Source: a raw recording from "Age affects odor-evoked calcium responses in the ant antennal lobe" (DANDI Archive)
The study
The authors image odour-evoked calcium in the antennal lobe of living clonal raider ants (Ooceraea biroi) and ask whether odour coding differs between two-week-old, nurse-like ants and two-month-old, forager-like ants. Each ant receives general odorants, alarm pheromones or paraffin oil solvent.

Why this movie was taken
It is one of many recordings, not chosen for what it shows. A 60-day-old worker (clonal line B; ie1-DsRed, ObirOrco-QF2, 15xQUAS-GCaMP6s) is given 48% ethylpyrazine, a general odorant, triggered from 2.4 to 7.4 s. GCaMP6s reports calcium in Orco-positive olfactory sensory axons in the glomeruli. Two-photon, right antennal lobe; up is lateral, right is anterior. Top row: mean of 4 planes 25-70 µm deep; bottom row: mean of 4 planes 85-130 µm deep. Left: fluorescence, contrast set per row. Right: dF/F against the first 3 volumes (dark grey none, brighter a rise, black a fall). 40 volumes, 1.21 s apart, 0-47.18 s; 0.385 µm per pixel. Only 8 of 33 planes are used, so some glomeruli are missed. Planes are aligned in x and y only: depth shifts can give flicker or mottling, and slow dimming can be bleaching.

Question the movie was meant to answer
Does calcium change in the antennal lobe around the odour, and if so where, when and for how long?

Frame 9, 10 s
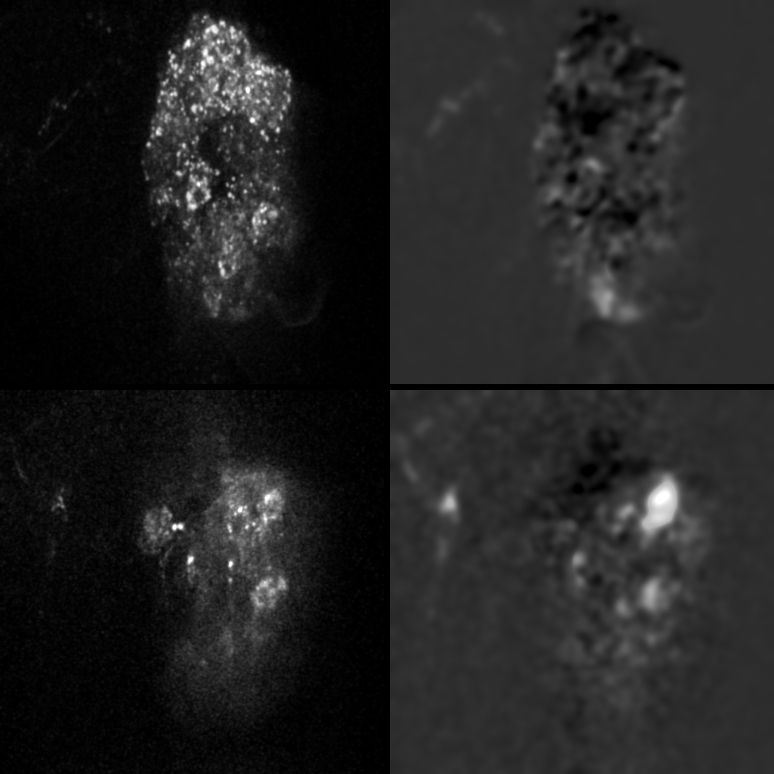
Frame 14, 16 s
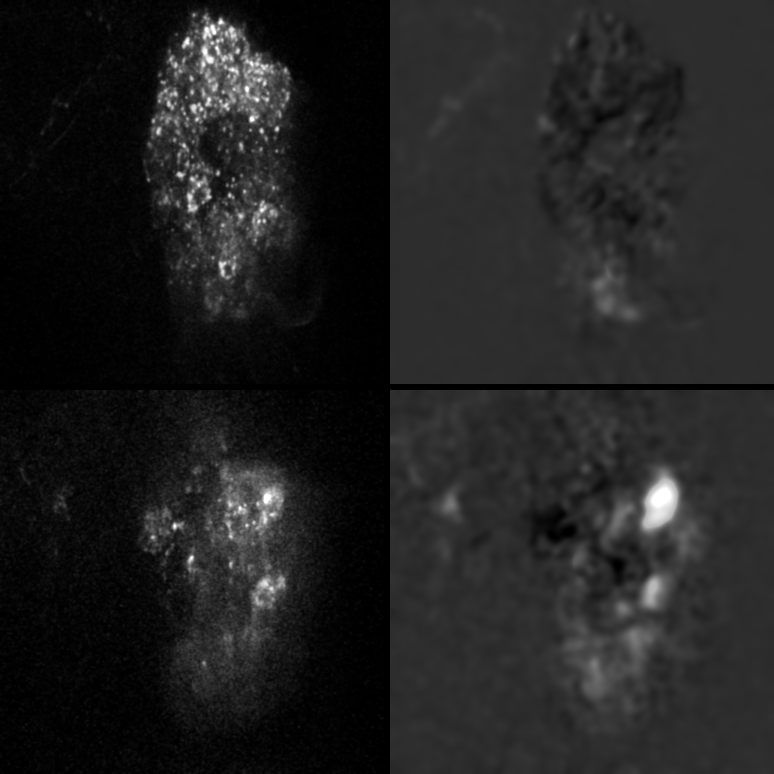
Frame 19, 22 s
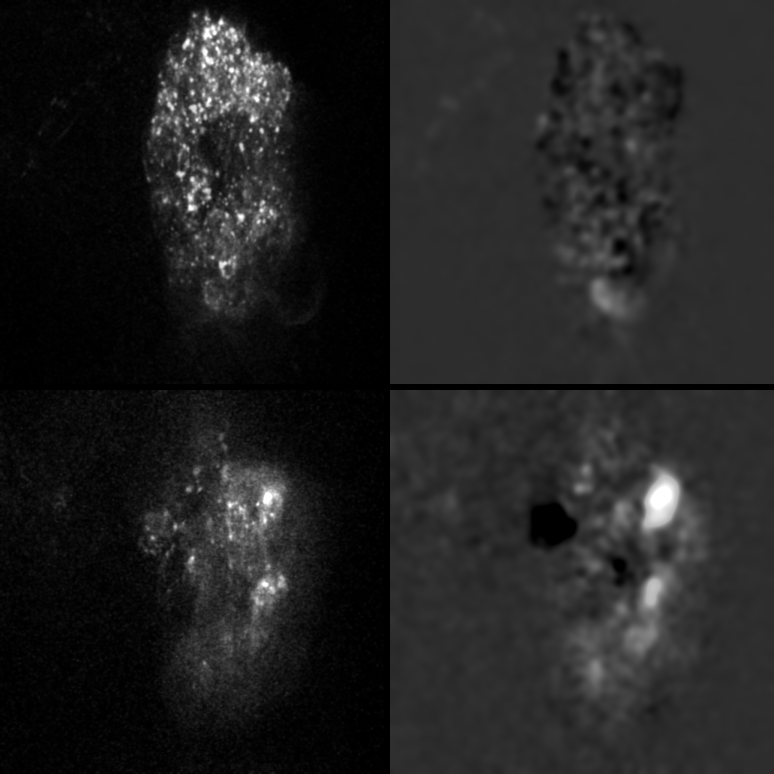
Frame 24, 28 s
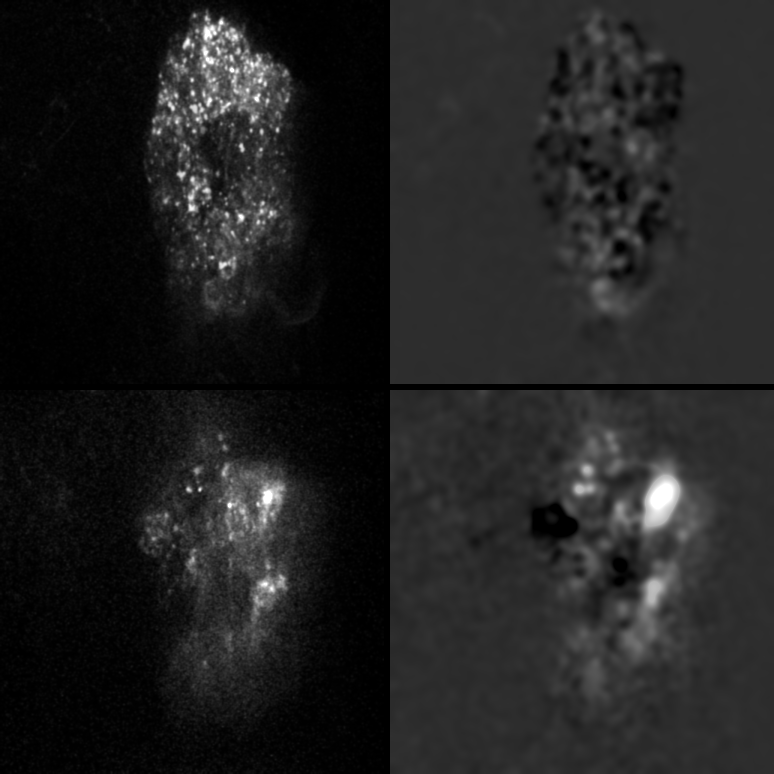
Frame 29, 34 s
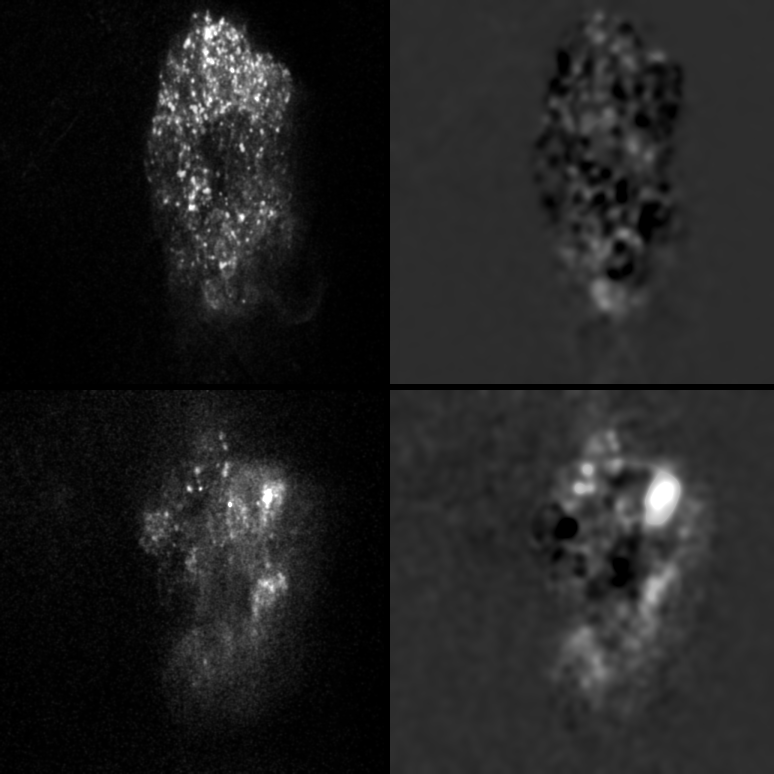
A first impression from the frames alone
Receptor axon calcium stays on for about 40 s after the odour window, with no visible decay. Seen: a compact glomerulus brightens at 6 s, rises steeply by 7 s, levels off at about 12-15 s and holds its place, outline and brightness to 47 s, through the jolts at 19, 45 and 47 s. Known: GCaMP6s usually decays within seconds once firing stops, so one brief calcium load would not give this plateau. Inference: this receptor type probably keeps firing, because ethylpyrazine lingers at the sensillum or the receptor shuts off slowly; slow calcium clearance in these terminals is also possible. A tonic input would act as a memory of recent odour rather than mark odour offset. The notes report the same result in a repeat trial.

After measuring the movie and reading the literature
Ant smell fibres stay active after odour pulse
After a five-second puff of ethylpyrazine, calcium in one cluster of ant smell-neuron endings kept climbing after the puff should have ended and stayed high to the end of the 47-second recording in both trials of one ant; a second ant showed a sustained but falling signal and a third showed none.

A smell neuron is usually expected to report when an odour is present. In this ant, one glomerulus at the front outer edge of the deep antennal lobe keeps reporting ethylpyrazine after the nominal five-second puff. A flat late phase was seen in 2 of 4 ethylpyrazine movies, both from one ant; a second ant's signal fell to 65% of peak, and a third ant showed none. No solvent movie, antennal odour measurement or sensillum recording was available, so the cause is untested.

In the main movie axonal calcium starts to rise at about 5-6 s, doubles by 7.3 s and keeps climbing after the trigger ends at 7.4 s, reaching about +300% at 40-47 s. The first reader's 'levels off at 12-15 s' is too early: pixels that never hit the display ceiling rise until about 25 s and end at 97% of peak. A ring of neighbouring tissue rises only about 30%. Averaging four planes without depth correction could distort the late level and did change the patch's outline. It is unlikely to create the effect, because a repeat with less late shift looks nearly the same.

The best account is continued drive: odour lingering at the antenna, or a receptor that turns off slowly. Calcium still rising after the puff argues against slow indicator decay alone. Isopropanol in another ant gave a transient at the corresponding place, but that movie moves badly and the match is not certain. Several results weaken a specific link to ethylpyrazine: a second glomerulus decays slowly with isopropanol, and another patch stays high under ethanol in the same ant. Fibres left of the lobe rise early and fade in the ethylpyrazine trials, so odour may be falling, unless the persistent glomerulus is near saturation.

A strong rival is calcium release from stores. In fly receptor terminals, a five-second odour gives signals of about 40-90 s with a delayed store-dependent part. That is the nearest known result; only the ant, the odour and this glomerulus are new. Prolonged tonic components are also known in ant projection neurons. In flies, receptor axons carried little information about past odour, so the memory idea is unsupported.

The source paper gives ethylpyrazine only as response counts, peaks and no excitation in six focal glomeruli; its figures could not be viewed. This is a repeatable response in one ant, of a known kind. An odour detector at the antenna, solvent trials and longer recordings in more ants would decide whether it is more.

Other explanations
1. Calcium released from stores in the axon terminals outlasts firing, about 28%. For: in fly receptor terminals a 5 s odour evokes signals of about 40-90 s with a delayed store-dependent component (PMC3226658); a delayed continuing rise fits. Against: nothing here separates it from firing.

2. Depth shift brings a brighter structure into the averaged planes, about 5% as main cause. For: falling pattern correlation and late change of outline. Against: steep, local, odour-timed rise, matched by a repeat with less late shift and by a second ant. It may shape the late level in all movies.

3. Slow GCaMP6s or calcium clearance alone, about 5%. Against: calcium keeps rising after the trigger. The isopropanol decay also argues against it, but only weakly because of motion.

4. Loss of presynaptic inhibition or circuit feedback, about 7%; untested.

5. Display artefact: never-saturated pixels give the same plateau. Rejected.

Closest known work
Nearest: PMC3226658 (opened), Drosophila receptor axon terminals. Same: 5 s odour and signals lasting about 40-90 s, odour-specific. Differs: fly, aequorin, other odours, intracellular stores implicated. What is left as new is only the ant, the odour and the single glomerulus with a flat late phase in one ant.

PMC5960692 (opened): Drosophila receptor axons, projection neurons and Kenyon cells. Same: a class of 'prolonged' responses in receptor axons. Differs: in most glomeruli positive responses returned to baseline within the 20 s recording, with photoionisation-checked stimuli; receptor axons carried little information about past odour, which argues against the memory idea.

PMC2841603 (opened): Camponotus projection neurons. Same: ants, slow return over several seconds and sometimes a prolonged tonic component. Differs: projection neurons, 1 s odour, shorter.

PMC11265976 (opened, source): slower decline for 3-hexanone in PGb with age; different odour and glomerulus.

PMC10334690 (tried as a guess at the authors' earlier paper; not in the open collection), so their earlier time courses remain unchecked.

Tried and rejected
Display saturation: repeated on never-saturated pixels, same shape. General brightening: surrounding ring only about +30%. Depth shift: pattern correlation compared between trials; it cannot be removed from 4-plane averages. The drift-tolerant maximum locked onto bright neighbours at baseline, so its amplitudes are smaller (about +220% in the main movie), but it gave the same late plateau. The second ant's movie has a strong motion episode (top correlation down to 0.18), so its peak value is uncertain. Tried to get trial order and subject ids for the other movies; the record text returned none. Both trials of the main ant start from a flat, low baseline, so the signal presumably recovers between trials, but the interval and order are unknown. Searches for very long insect receptor responses found nothing on ants with ethylpyrazine.

